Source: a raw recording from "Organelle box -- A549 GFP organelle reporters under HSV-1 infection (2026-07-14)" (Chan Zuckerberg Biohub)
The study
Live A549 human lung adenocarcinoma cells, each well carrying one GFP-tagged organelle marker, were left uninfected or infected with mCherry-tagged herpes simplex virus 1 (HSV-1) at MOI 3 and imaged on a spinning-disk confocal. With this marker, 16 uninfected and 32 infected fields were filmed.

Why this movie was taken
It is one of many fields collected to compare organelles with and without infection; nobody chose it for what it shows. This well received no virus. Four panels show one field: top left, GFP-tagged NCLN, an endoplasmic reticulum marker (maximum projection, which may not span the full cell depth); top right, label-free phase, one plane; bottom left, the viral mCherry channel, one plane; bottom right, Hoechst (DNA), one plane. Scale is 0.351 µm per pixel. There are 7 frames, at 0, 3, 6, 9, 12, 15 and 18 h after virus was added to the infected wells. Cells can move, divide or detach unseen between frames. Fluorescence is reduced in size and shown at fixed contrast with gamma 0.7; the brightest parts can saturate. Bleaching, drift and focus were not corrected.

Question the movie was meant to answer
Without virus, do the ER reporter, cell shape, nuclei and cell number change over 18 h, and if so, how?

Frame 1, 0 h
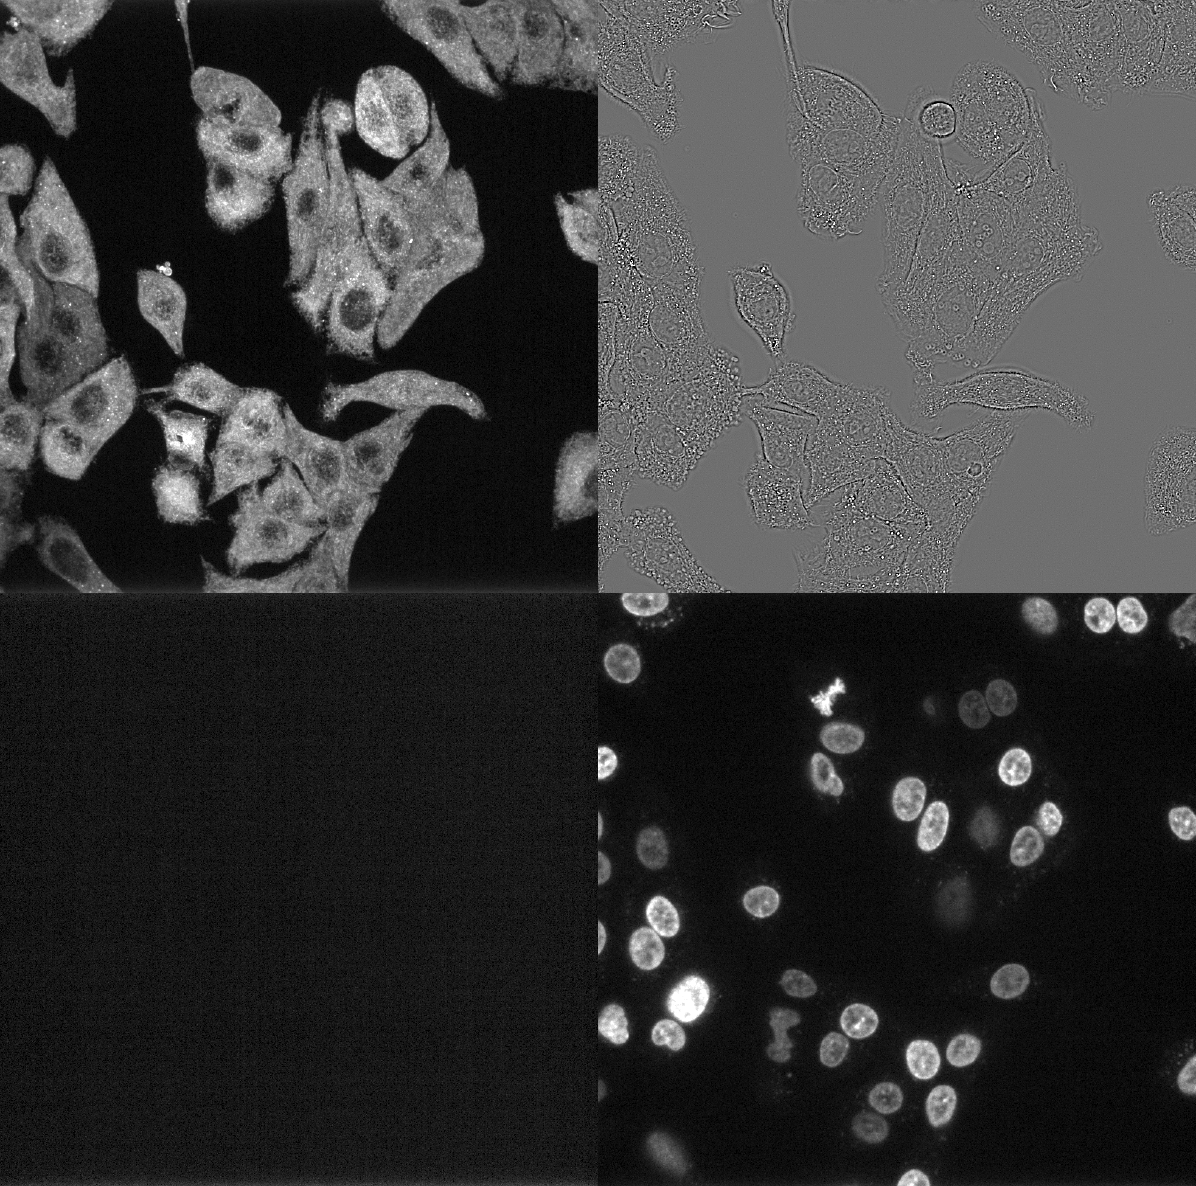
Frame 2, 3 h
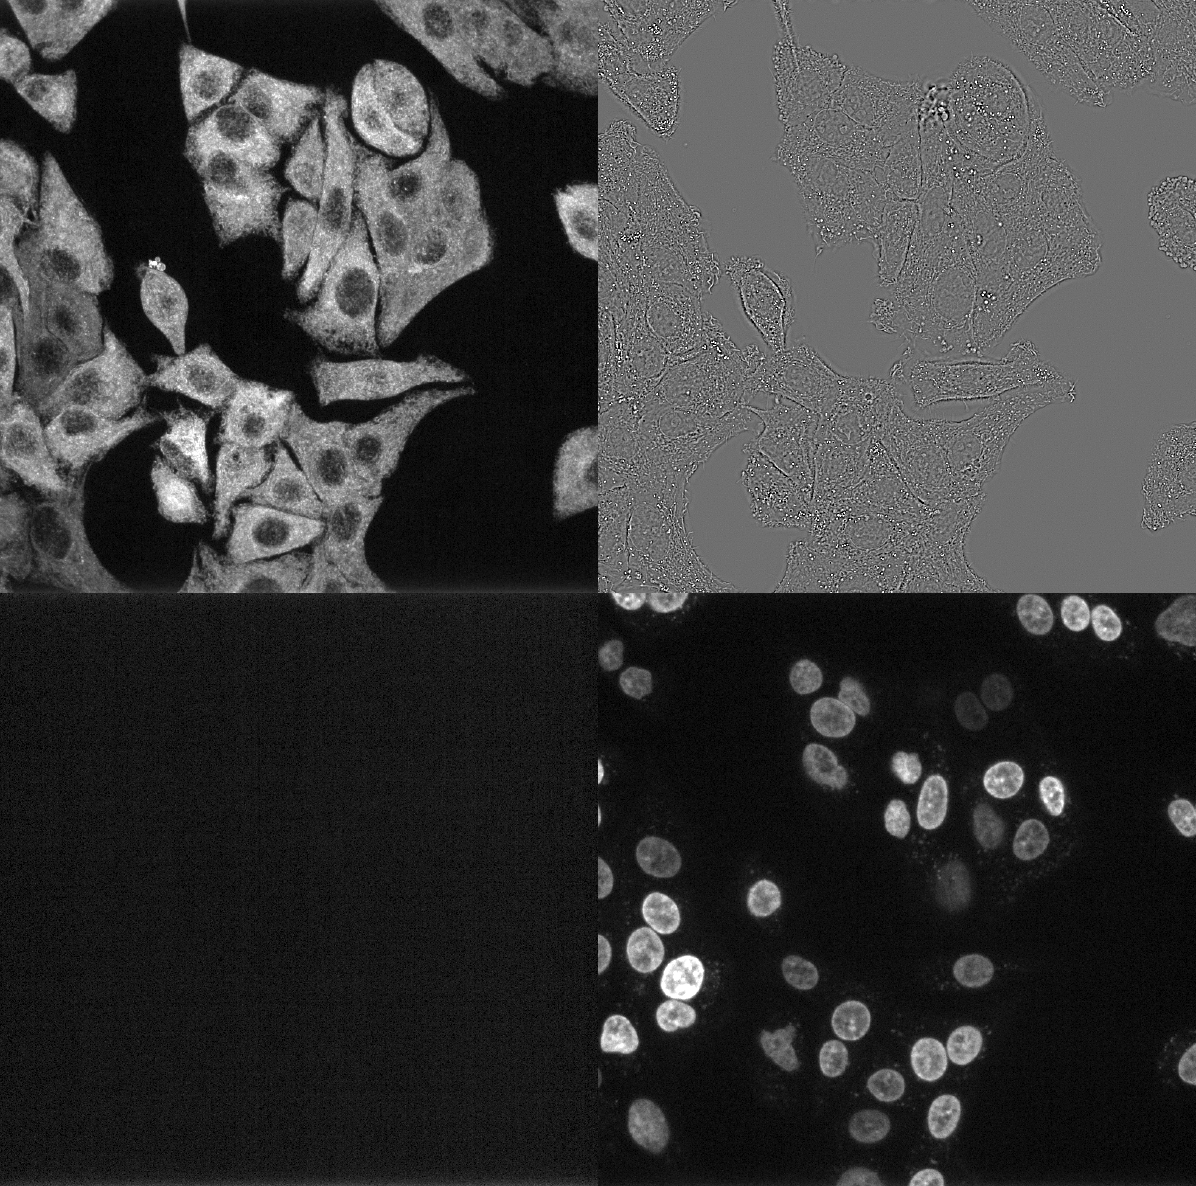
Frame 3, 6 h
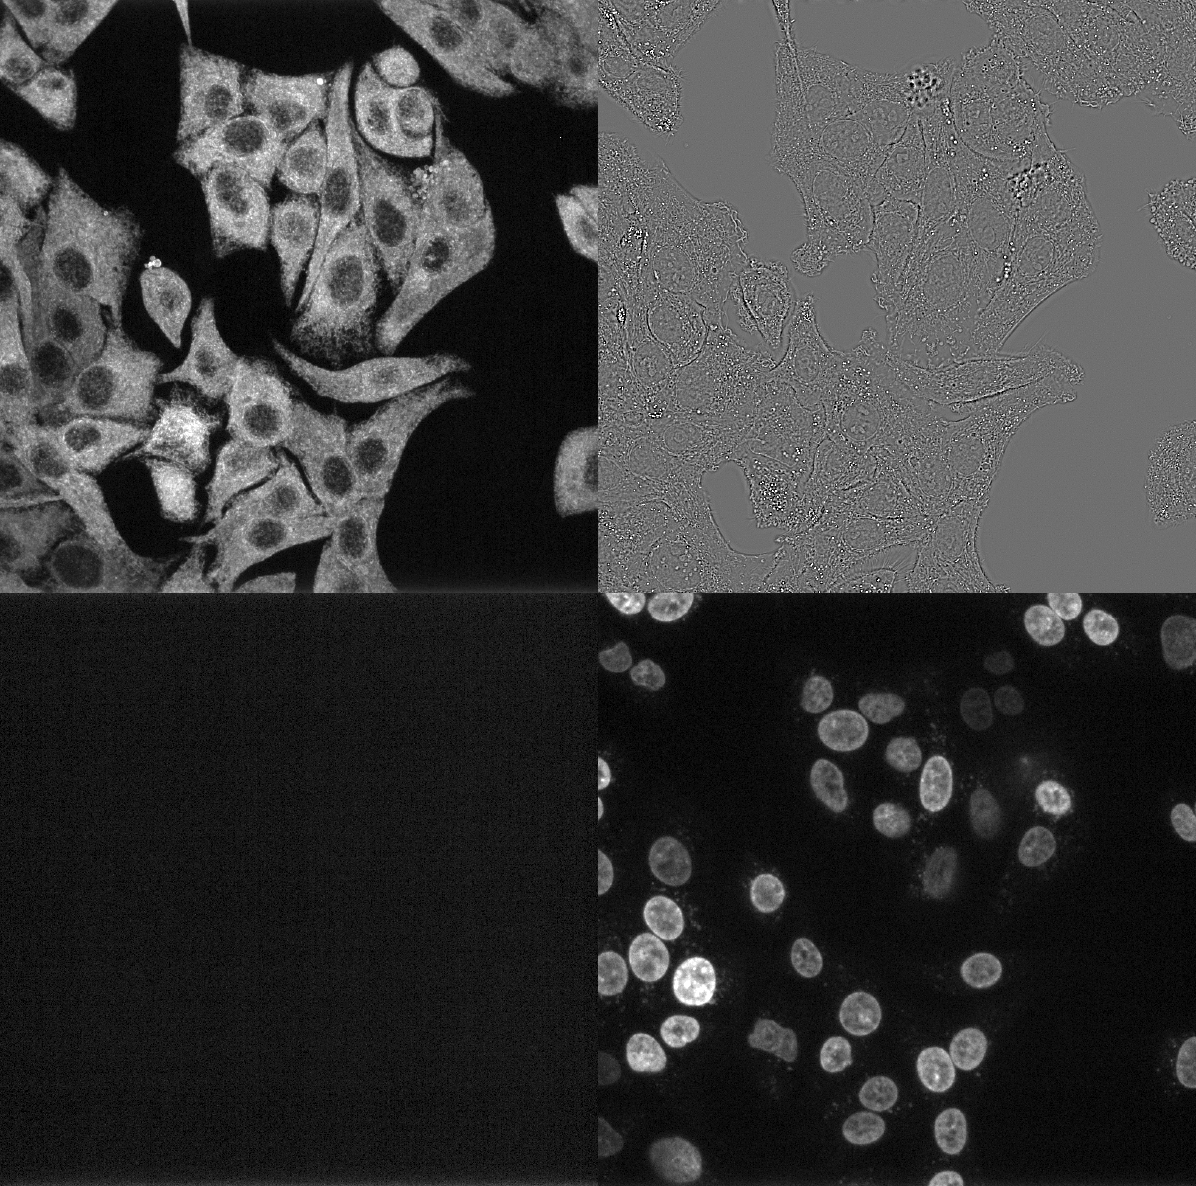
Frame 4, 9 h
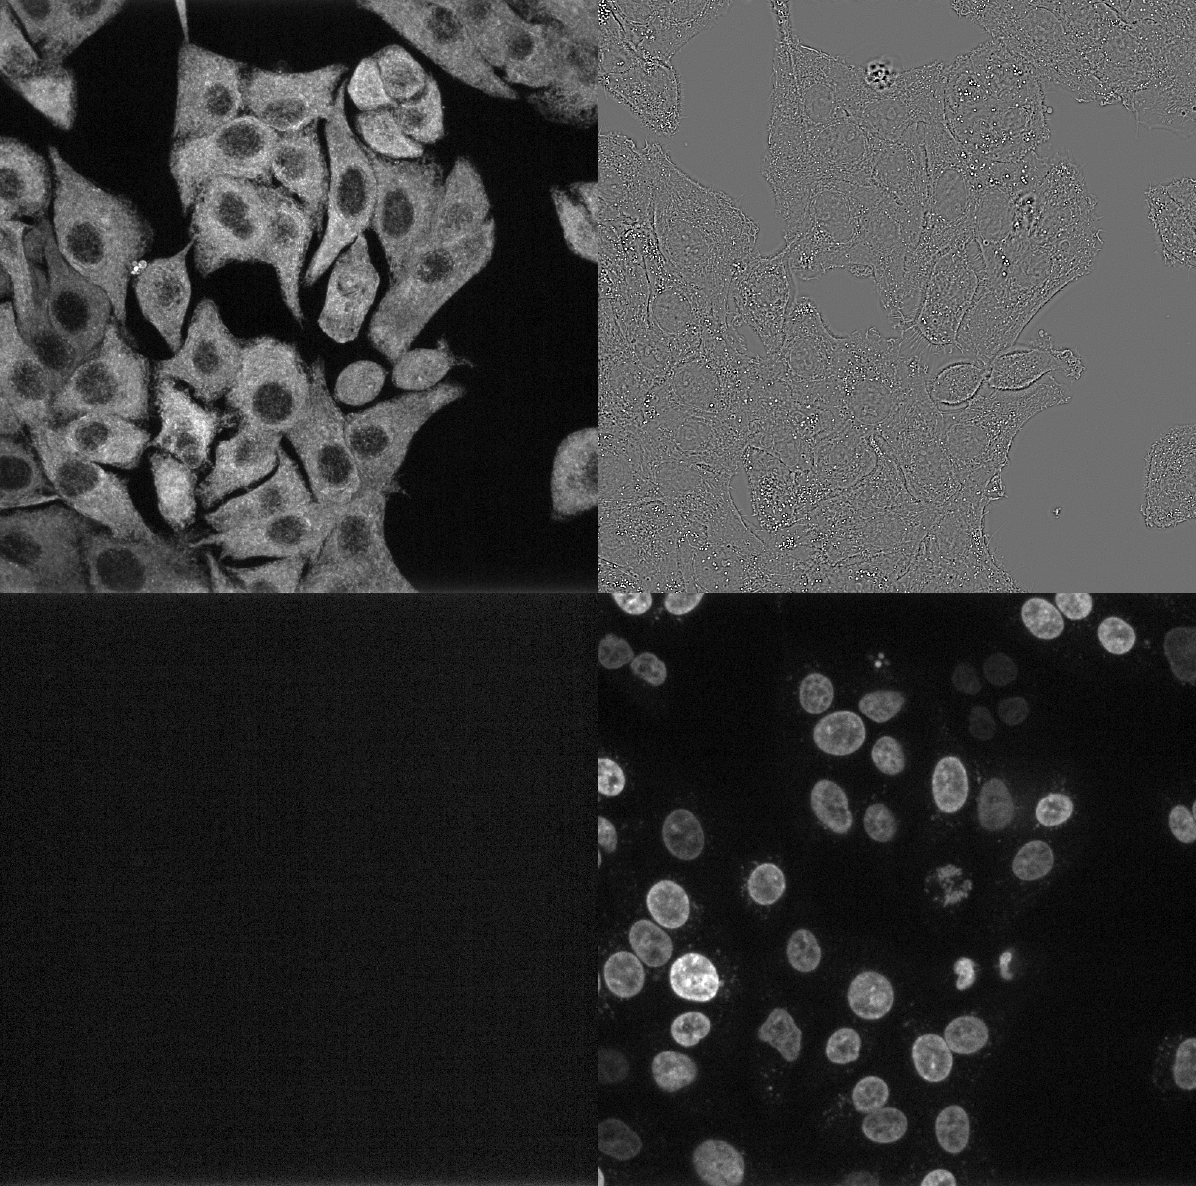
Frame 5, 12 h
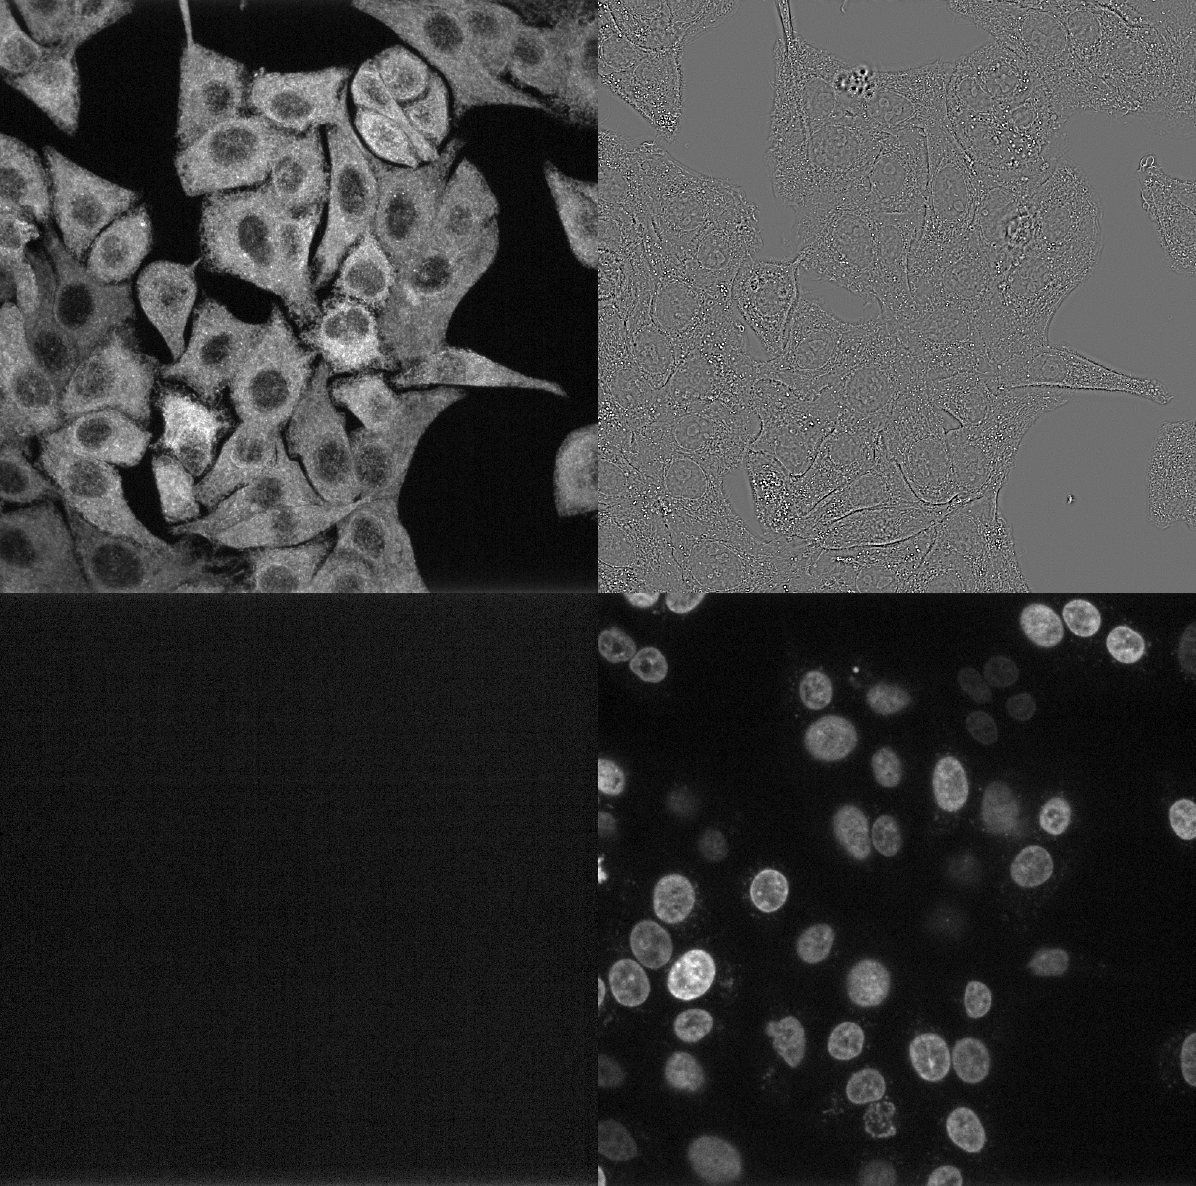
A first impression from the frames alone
Cohesive small colony with Hoechst-dim nuclei that proliferates inside the sheet without dispersing. Two ER-bright cells become three bodies by 6 h and four by 9 h, each stage with a matching number of dim nuclei. They stay tightly packed inside one rounded outline, while daughters elsewhere flatten and mix within about 3 h. The nuclei are as sharply outlined as bright in-focus ones, so simple defocus is unlikely. The cells combine low Hoechst, bright ER and strong mutual cohesion, and keep these traits as they divide. Dye efflux through ABCG2 is established in a minor A549 subpopulation; that it acts here is inference. Partial defocus of a taller colony, or chromatin that binds less dye, remain alternatives.

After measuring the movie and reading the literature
One tight lung-cancer cell cluster holds little dye
In an uninfected well, one pair of closely packed lung cancer cells, holding about three to seven times less DNA dye than typical neighbours, became four cells that stayed together and stayed dim; why they hold so little dye was not tested.

The cause of this finding is untested: no efflux inhibitor, transporter label, second DNA reporter or nuclear z-stack exists here, and the dye protocol is not recorded.

What is seen is one family-like group, in 1 of 6 movies. Two adjacent cells share a smooth outline; there are three nuclei by 6 h and four from 9 h, and all four stay together to 18 h. Neither division was caught. Nuclear Hoechst is 0.31 of the field median at 0 h and 0.15-0.19 from 3 h on. At 3, 6 and 9 h every colony nucleus is dimmer than every other accepted nucleus.

Simple defocus is unlikely: nuclear edges are as sharp as the field's, whereas a blurred nucleus scores clearly lower. The Hoechst panel is one plane, though, and colony nuclei are smaller than others after 9 h, so some section effect remains possible. The ER panel is a projection and may exaggerate a shared outline or brightness.

Between 0 and 3 h, before dividing, 2 of 2 founders kept 0.49 and 0.56 of their signal; 14 tracked neighbours kept a median of 0.94. Low retention, perhaps efflux, fits, and A549 has a known ABCG2-linked Hoechst-low population (PMC5113006). But several measurements count against reading this as efflux. In the main field brighter nuclei generally lost more, not less. A bright non-dividing nucleus in field_B_1_1 lost about four fifths over 18 h, and a dim cell in field_A_1_7 did not fall at first. After 3 h the colony faded about like the field. A newly divided daughter in field_B_1_1 also nearly halved. An earlier division is thus a serious rival: of four mothers followed, one gave clearly dim daughters, a second gave one dimmer, blurred daughter, and two did not. I put low retention at about 50% and division-linked loss at 28%.

The proposed bundle of dim, ER-bright and unusually cohesive does not hold as one phenotype. The ER excess fades; by 18 h two of four cells are at the 33rd percentile. Two sister pairs elsewhere also stay neighbours, at distances like the colony's mean. The colony is more compact in area per cell, but packed A549 colonies are already described (PMC11493642). Dim cells occur without a colony in field_A_1_7, and a compact group with bright nuclei occurs in field_B_1_1.

What is left as new is small: one group seen to remain dim and together while dividing in a sheet. Its practical lesson is that Hoechst intensity here should not be read as DNA content without a retention control.

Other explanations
1. Earlier division left the founders with little dye (about 28%). For: of 4 mothers followed, 1 (field_B_1_1) gave daughters at about 0.25-0.54 of the median, and 1 more gave one daughter at 0.39-0.65, blurred; 2 kept daughters at about 0.6-1.4. The main field's 9 h division near (347,279) was followed by a nucleus at 0.18-0.44, but it is blurred and the lineage unproved. Daughters can go on losing dye. Against: colony divisions themselves changed the ratio only from 0.19 to 0.15, and the 0-3 h halving had no division.
2. Low uptake by a compact, little-spread group (about 12%). Against: compact bright cells exist in field_B_1_1; the signal falls first rather than rising.
3. Chromatin binding less dye (about 5%). Against: normal texture; rapid early fall.
4. Optical section off the nuclear middle, or tall cells (about 5% as main cause). For: colony nuclear area is 89-101 µm2 against 134-159 µm2 at 9-18 h. Against: equal area at 0 h (118/120) when already dim; sharp edges at all times. Recent division also explains small nuclei.
5. Bleaching alone (under 1%): neighbours had the same exposure.
Cohesion: ordinary sister adhesion, as in packed A549 colonies, suffices.

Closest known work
Nearest: PMC5113006 (opened in passages): A549 Hoechst side population, correlated with ABCG2, 2% after passage rising to about 20%; sorted ABCG2-high or -low single cells regenerate both states by 30 days. Same: line, dye, low-Hoechst minority. Different: suspended cells by flow cytometry; no live lineage or spatial view. Left as new: one family seen to stay dim and together through division in an adherent sheet.
PMC11493642 (opened in passages): A549 holoclones are round, packed, epithelial colonies. Same: compact form. Different: no Hoechst efflux measured in the passages read.
PMC6123973 (opened in passages): live cells efflux Hoechst to varying degrees during imaging; insignificant in H322.
PMC6883680 (opened, one passage): A549 holo-, mero- and paraclonal subpopulations.
PMC2234429 (opened in passages): expression profile of sorted A549 side population.
PMC11468280 (opened; search words gave no match).
PMC3302833 (not opened; abstract opening): H460 side population proliferates and self-renews.

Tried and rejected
ER level does not generally predict Hoechst: rho -0.34 to 0.19 across 11 tests, weakly negative with p below 0.05 in 3 (main 18 h, field_B_1_4 0 and 18 h), uncorrected.
Similar Hoechst between nearest neighbours: main field p 0.008 and 0.003 (includes the colony itself), but 0 of 3 other control fields (p 0.12-0.61), so patchiness is not general.
Faster loss in dim cells as a general rule: not supported.
First segmentation failed and was rewritten. The 6 h large colony nucleus has an imperfect outline (solidity 0.87). A GFP threshold merged the colony with the sheet; seeded watershed worked except at 18 h. Field_B_1_4 at 3 h is anomalously dim in both channels, so it was set aside. A debris-like body beside the colony appears to remain outside it, so it is unlikely to be the third cell.
PROCESSING: GFP is a maximum projection, so overlap or height could affect the shared outline and ER brightness. Hoechst is one plane, so a nuclear section, not total DNA, is measured; sharp edges argue against simple defocus but not all section effects. Saturated bright nuclei make their loss and the contrast underestimates. The black point is unknown. Three-hour gaps hide the divisions.

